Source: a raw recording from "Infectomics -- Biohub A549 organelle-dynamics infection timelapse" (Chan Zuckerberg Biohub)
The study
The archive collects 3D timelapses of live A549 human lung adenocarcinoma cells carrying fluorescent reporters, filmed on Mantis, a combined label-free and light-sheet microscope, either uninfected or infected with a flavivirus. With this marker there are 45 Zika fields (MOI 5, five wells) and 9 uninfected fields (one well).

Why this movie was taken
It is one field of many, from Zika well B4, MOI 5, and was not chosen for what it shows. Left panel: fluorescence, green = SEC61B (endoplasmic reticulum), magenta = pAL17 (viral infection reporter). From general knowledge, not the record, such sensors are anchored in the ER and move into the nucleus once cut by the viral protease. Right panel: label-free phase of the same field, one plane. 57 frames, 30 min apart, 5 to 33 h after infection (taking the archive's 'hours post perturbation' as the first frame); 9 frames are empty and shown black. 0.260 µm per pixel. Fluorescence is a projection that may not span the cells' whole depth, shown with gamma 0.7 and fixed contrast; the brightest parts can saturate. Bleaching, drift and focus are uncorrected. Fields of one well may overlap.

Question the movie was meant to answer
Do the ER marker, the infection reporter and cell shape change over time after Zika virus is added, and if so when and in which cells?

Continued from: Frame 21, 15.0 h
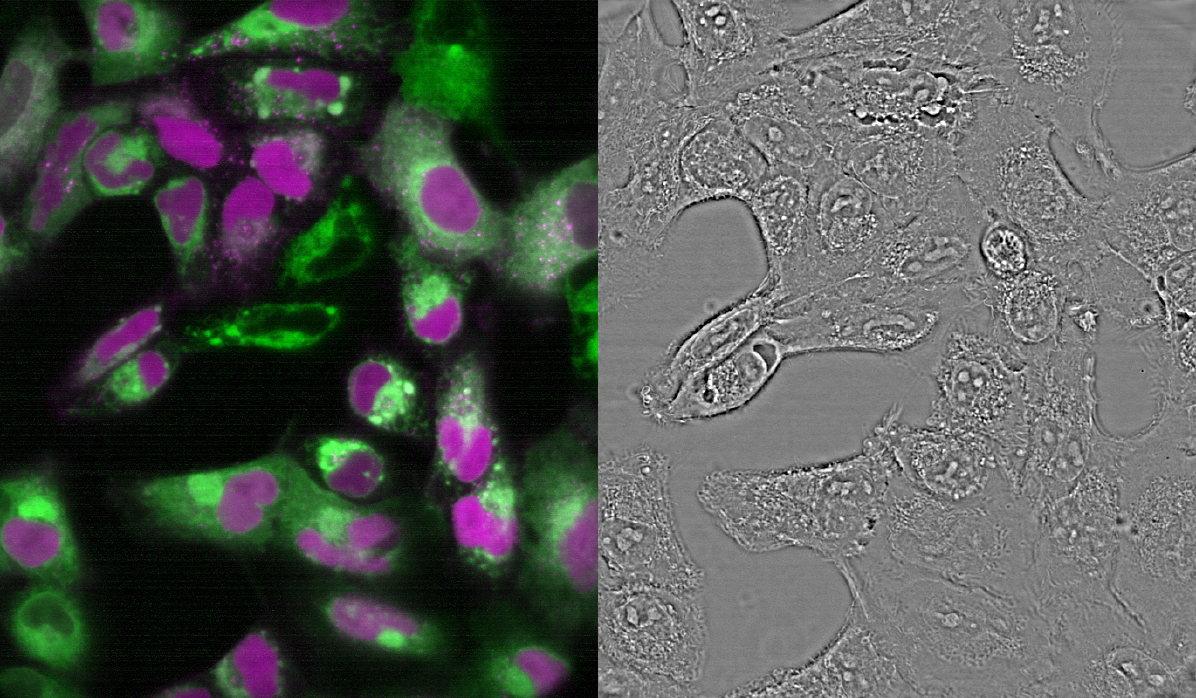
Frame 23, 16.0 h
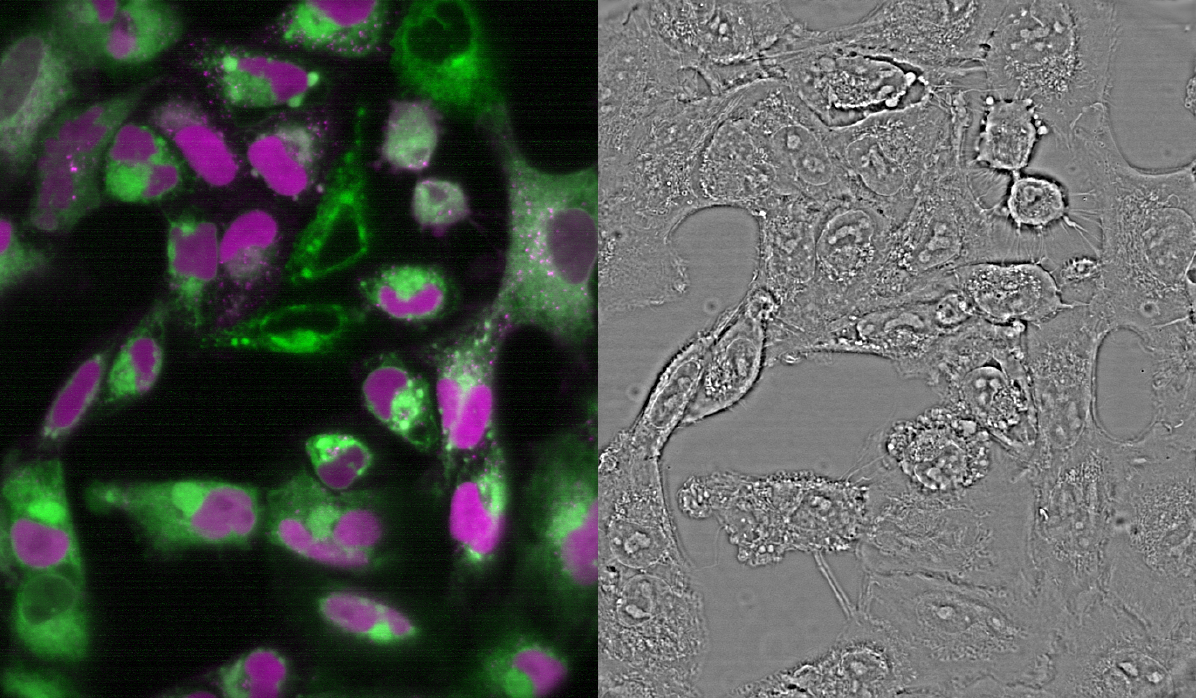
The large upper-right cell is dividing, at nearly 16 h with virus and after its pAL17 had already shifted strongly into the nucleus. By 15.5 h it has pulled in over retraction fibres and most of its nuclear pAL17 has gone, leaving a darker core. At 16.0 h two small, rounded, blebbing daughters lie joined by a thin bridge, neither with a pAL17-filled nucleus. The envelope probably broke down around 15.5 h, with re-import still to come. Because its cytoplasm had lost more than half its signal over the preceding hours, its earlier nuclear gain points to cleavage and not simply to preparation for division.

In the cell just below, the nucleus bends from a compact lobe into a crescent around its dense ER, which stays about the same size. This suggests ER or centrosome-linked material pressing into the nucleus, with a viral contribution likely. The dense-ER cell above the lower flat cells becomes contracted and blebby, while its left flat neighbour retracts and ruffles. Their nuclei stay intact and hold about three and five times the cytoplasmic pAL17, below and near the field median of almost 5. Cortical stress therefore accompanies protease activity here, without completed death.

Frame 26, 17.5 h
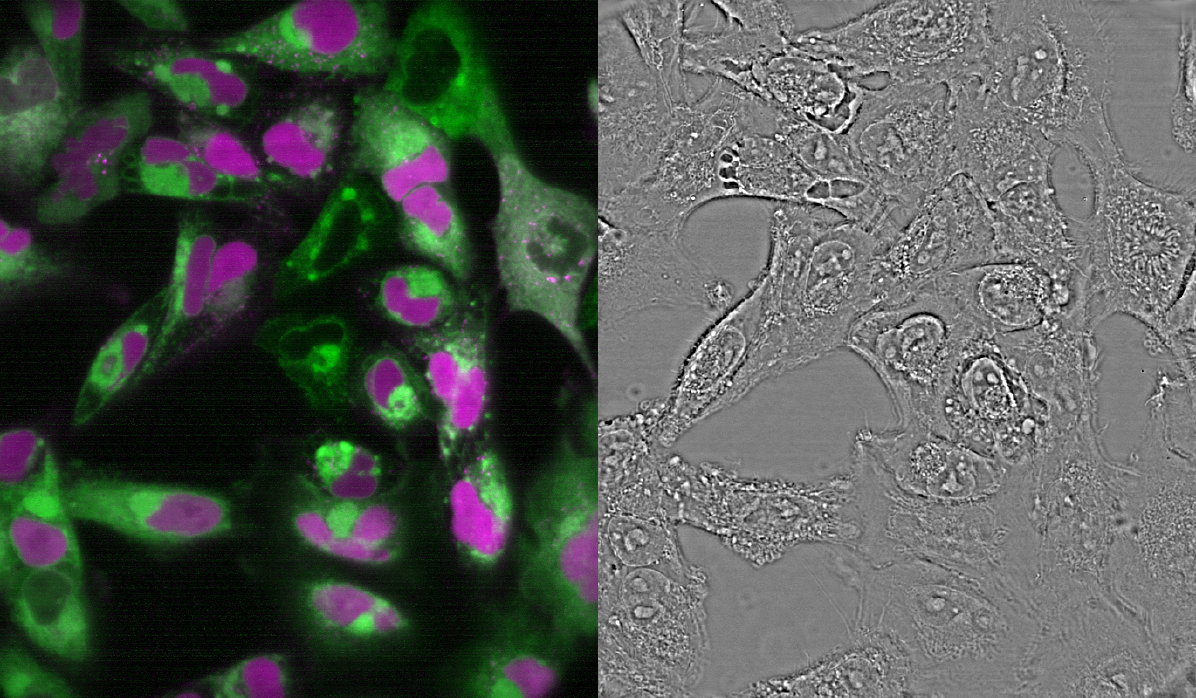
Another cell appears to enter mitosis at 17.5 h, and unlike its neighbours it shows no protease signal. The large cell at the right edge kept a smooth, dim pAL17-filled nucleus through 17.0 h, its nucleus-to-cytoplasm ratio about 0.8 when most cells stood well above 3. Half an hour later a ragged dark ring with a brighter centre replaces it, reporter puncta sit around it and granules radiate outward in phase. This suggests prometaphase chromosomes after envelope breakdown, although the cell has not yet rounded.

The 16.0 h daughters of the upper-right division reimport pAL17: both nuclei refill by 16.5 h and strengthen by 17.0 h. Nuclear brightness then nearly levels off, but the cytoplasm keeps clearing, so the ratio in one daughter reaches about 6.6 at 17.5 h against 2.9 in the mother. Re-import explains the refilling; continued cleavage probably explains the emptier cytoplasm.

In the upper-left cell with ER in its nuclear notch, clear vacuoles appear at the margins by 17.0 h, with lacy SEC61B strands near one group. Zika can cause vacuolation, but macropinocytosis or stress is possible. The pAL17-poor cell retracts its tail and respreads, while its compact ER mass persists. The blebbing dense-ER cell smooths, again suggesting reversible cortical stress.

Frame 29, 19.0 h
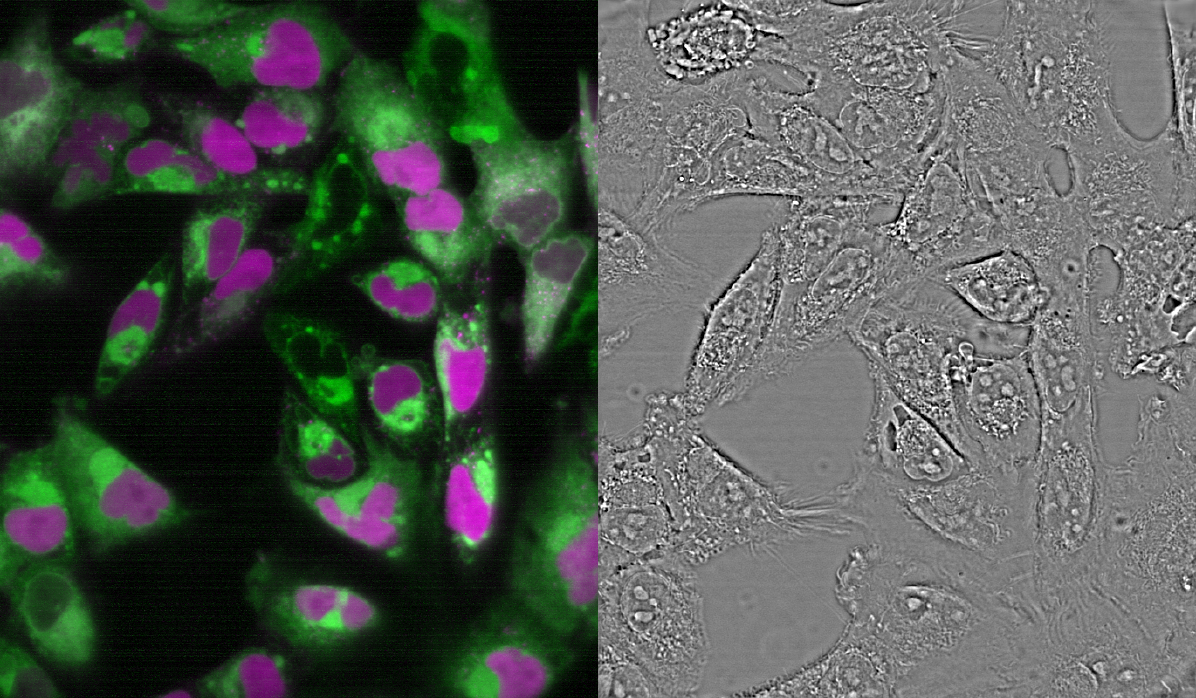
The right-edge cell does divide, confirming the mitosis suspected at 17.5 h: two daughters are present by 18.0 h, and both have ER-bounded nuclei by 18.5 h. These nuclei refill only dimly, like their mother's, although pAL17 is abundant in the cytoplasm. Most of their reporter probably remains uncut, so there is no sign of strong protease activity in them at 19 h.

The ER-rich upper-left cell carrying compact bodies instead shows worsening stress. It extends a broad clear protrusion at 18.0–18.5 h, then contracts into a densely blebbed body by 19.0 h as its nuclear pAL17 fades. Leakage through a damaged envelope could explain this, as could nuclear tilting during contraction; death is not established.

The vacuoles in the notched cell below it largely disappear by 18.5–19.0 h, favouring transient macropinosomes or folds over progressive viral vacuolation. SEC61B bodies persist around the central pAL17-poor nucleus, while the tapered cell's bilobed nucleus becomes compact, again showing reversible deformation.

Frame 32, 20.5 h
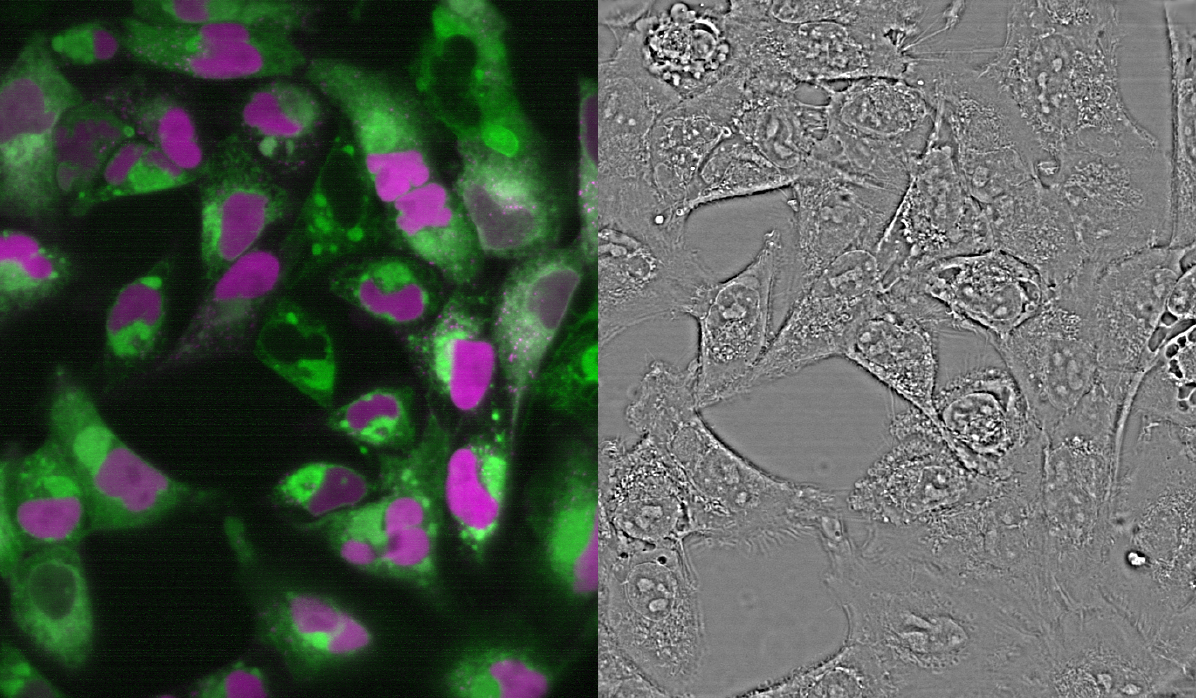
The dense-ER cells now show the most sustained shared pattern: ER packed against one side of the nucleus while the nucleus bends around it. In the small central cell, a hollow ring of SEC61B persists as the nucleus changes from rounded at 20.0 h to crescent-shaped at 20.5 h. Its upper neighbour keeps ER in a kidney-shaped nucleus throughout. Both nuclei now hold about seven to eight times the cytoplasmic pAL17, against little more than parity at about 10 h, so the reporter supports infection in the cells with this arrangement. In other work on A549 cells, Zika replication vesicles and modified ER gather at the centrosome, within a vimentin cage (PMC13288479), which could produce such a mass. A kidney-shaped nucleus alone is weak evidence, since crowding can cause one.

The touching nuclei of the upper-right pair become more lobed while staying filled, so deformation does not release the reporter. The right-edge daughters stay dim, at about 1.3–1.4 times their cytoplasm, as one migrates off, trailing a long tail.

In the upper-left blebbing cell, bright nuclear pAL17 is visible again by 20.5 h, favouring tilting over the envelope leakage I proposed. Its blebs have enlarged, so it remains under stress and could still be dying.

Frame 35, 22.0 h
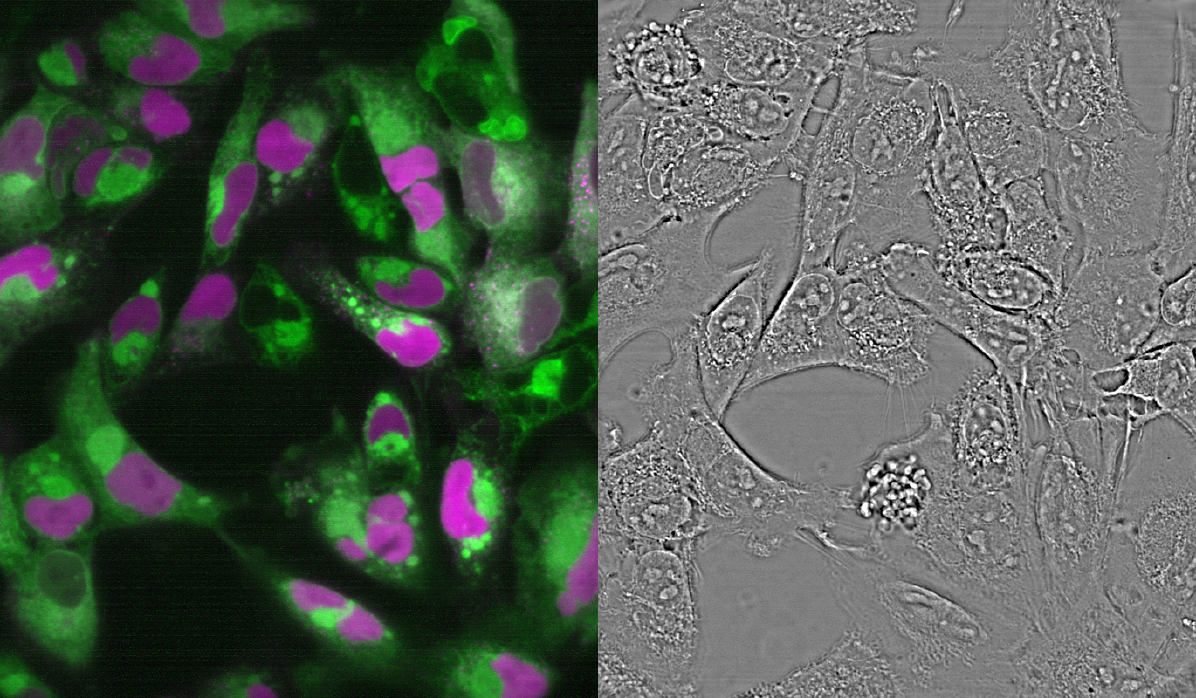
One dense-ER cell now collapses and probably dies, the clearest candidate death so far. At 20.5 h the cell beside the lower multilobed nucleus is intact, with ER packed against a pAL17-filled nucleus. By 21.0 h it is a cluster of blebs, its SEC61B broken into pieces around small pAL17-containing bodies. Most of its fluorescence is gone by 21.5 h, while the blebbed body persists in phase to 22.0 h. This abrupt sequence fits apoptosis followed by membrane leakage, although lifting out of the fluorescence projection could also dim it.

Its nucleus was never bright, but its nucleus-to-cytoplasm pAL17 ratio had climbed from 0.8 at 10.0 h to 2.2 at 13.0 h and 4.3 at 19.0 h as its cytoplasm emptied. Protease activity therefore probably preceded collapse by about 8 h. Zika is a likely cause, though most living neighbours have ratios as high or higher, so cleavage alone does not predict when a cell dies.

Dense ER does not predict it either: the small cell above keeps its hollow SEC61B ring as its nucleus rounds from crescent to oval, and the upper-left blebbing cell has not fragmented. A strongly pAL17-positive cell turns and migrates, stringing SEC61B-rich bodies along its tail. Its ratio has held near 6 to 7 since about 17 h, so most of its reporter is probably already cut.

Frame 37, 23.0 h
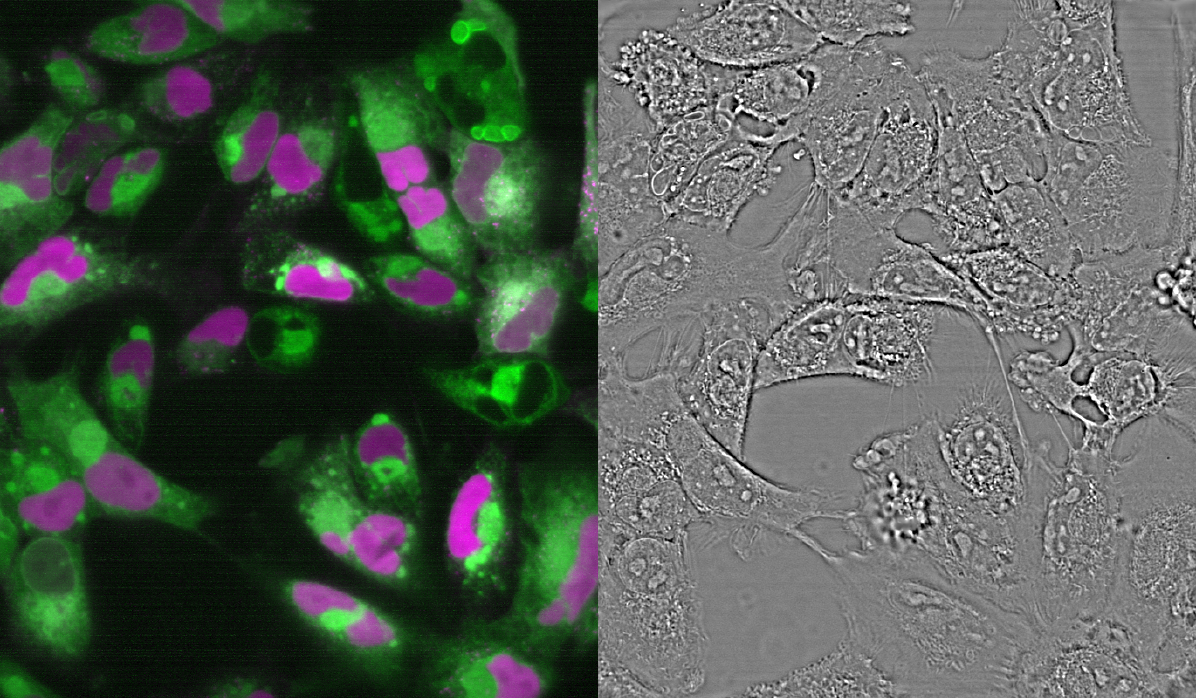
The two right-edge daughters, dim since their birth at 18 h, now begin to move pAL17 into their nuclei. Their nucleus-to-cytoplasm ratios, about 1.3–1.4 at 20.5 h, reach 2.9 and 3.8 at 23.0 h, while their ER gathers loosely beside the nucleus. Protease activity evidently starts about 10 h later in this lineage than in most of the field. Later infection by neighbours' virus or slower replication could explain that.

One pAL17-poor cell, at the top right, shows its ER folded into hollow bodies. At 22.0 h it held bright, mostly solid-looking SEC61B patches at two ends; by 23.0 h both contain sharp rings around dark centres. Other work describes ER-derived vacuoles in Zika infection, but stressed ER or membrane whorls from SEC61B overexpression could look similar, and this cell cannot report protease well.

The strongly pAL17-positive cell moves toward its string of SEC61B bodies, which cluster around its nucleus, while a thin fibre stretches from the opposite side. What I called its tail at 22.0 h was therefore at, or became, its front. The collapsed cell stays dark in fluorescence and loses crisp blebs in phase, strengthening the case for death. Another cell, partly cut off at the right edge, is blebbing by 23.0 h; its fate is unclear. The small central cell keeps its hollow ER ring.

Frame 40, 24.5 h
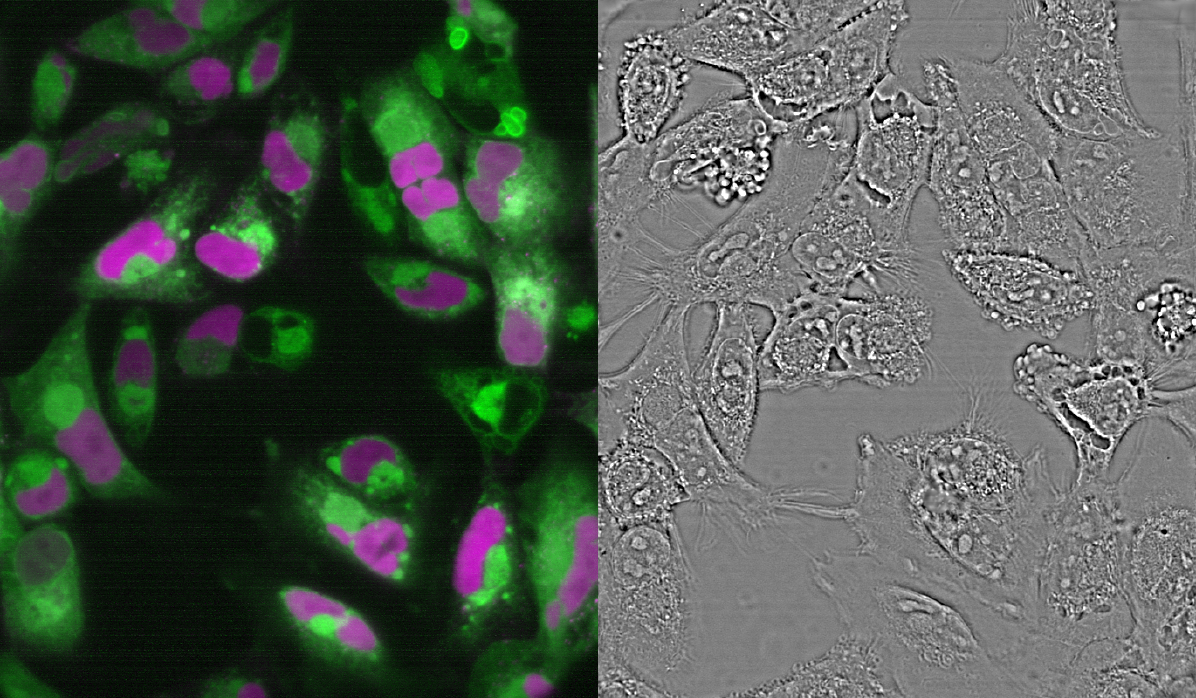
A second cell collapses, and its sequence looks much like the death at 21 h. In the upper-left cell, dense ER sits in a cleft, pAL17-filled nucleus at 23.0–23.5 h. The cell tightens at 24.0 h, its visible nucleus shrinking beside a rounder ER mass. By 24.5 h it is a cluster of blebs, with ragged SEC61B remnants and almost no pAL17. Losing the soluble nuclear reporter while membrane-bound SEC61B remains fits apoptosis with leakage. The cell is apparently one of the upper-left daughters born at 14.5 h, and since 17.5 h its nucleus held about four to six times the cytoplasmic pAL17, so Zika is a likely cause. The right-edge blebbing cell now also shows only a ragged SEC61B mass, so it is probably dying too. The earlier corpse disperses or lifts out of the phase plane.

The two late-reporting daughters at the right convert: both ratios pass 5 by 24.5 h, and ER condenses beside their nuclei over the same hours.

Near the left edge, a nucleus long filled with pAL17 curves into a crescent around rounded ER, extending that pattern. The hollow SEC61B bodies at the top right persist but regroup rather than multiply, arguing against rapid progressive vacuolation. Two strongly pAL17-positive cells migrate together, their nuclei still bright and not saturated, so their cleavage has probably reached a plateau.

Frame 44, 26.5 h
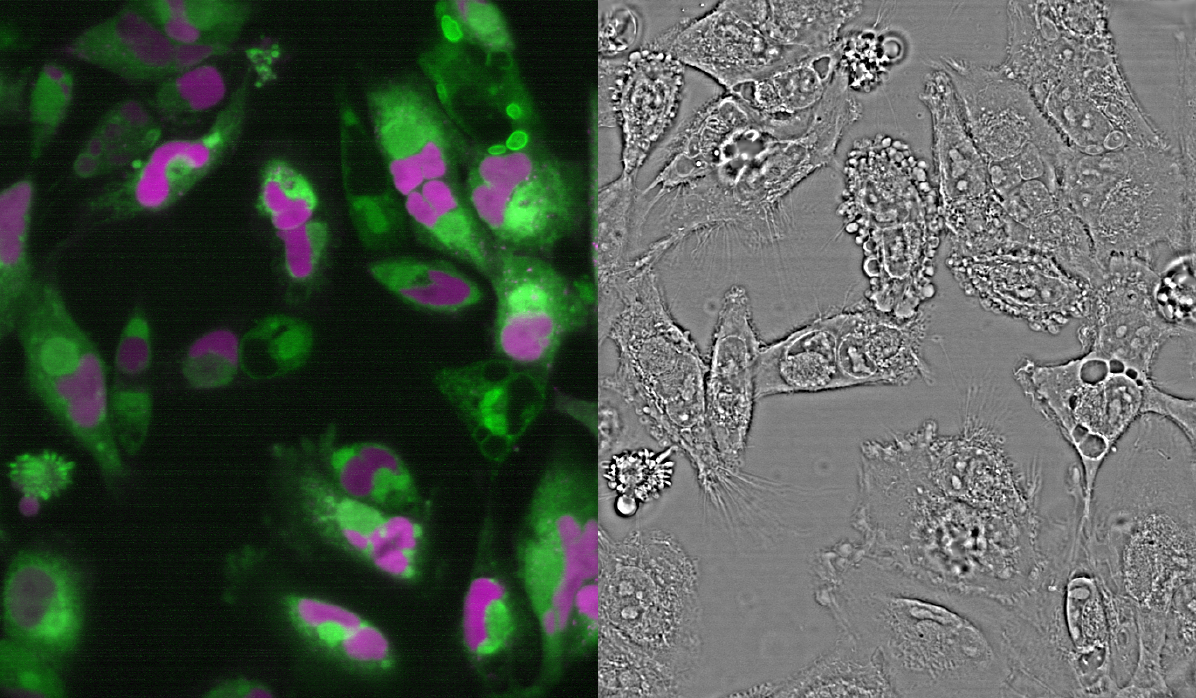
Cell death is becoming more frequent, with two more cells collapsing. The left-edge cell, whose crescent nucleus wrapped rounded ER, is intact at 25.0 h but a cluster of blebs by 25.5 h, with pAL17 confined to a shrunken core. By 26.5 h it keeps spiky SEC61B remnants and one small pAL17-containing bleb. A small cell near the top similarly becomes SEC61B fragments by 25.5 h. This fits apoptosis, probably from Zika. Both had long shown protease activity: the left-edge cell's nucleus-to-cytoplasm ratio rose from 0.9 at 6 h to about 7 by 18 h, some 7 h before collapse, and the small cell's from 2.6 at 16.0 h to about 8. The small cell is apparently the sister of the one that collapsed at 24.5 h, so the two siblings die about an hour apart.

The same ER–nucleus arrangement persists in living cells: the strongly pAL17-positive migrating cell's nucleus bends into a C around ER with a dark centre. Its former companion instead contracts against another neighbour, and both are blebbing by 26.0 h with filled, deformed nuclei, so their fate is open.

In the triangular pAL17-poor cell, clear slits become rounded vacuoles outlined by SEC61B. Swollen ER could explain this; vacuoles are a signature of paraptosis in Zika-infected neural progenitors (PMC9555206). Other vacuoles might simply displace ER.

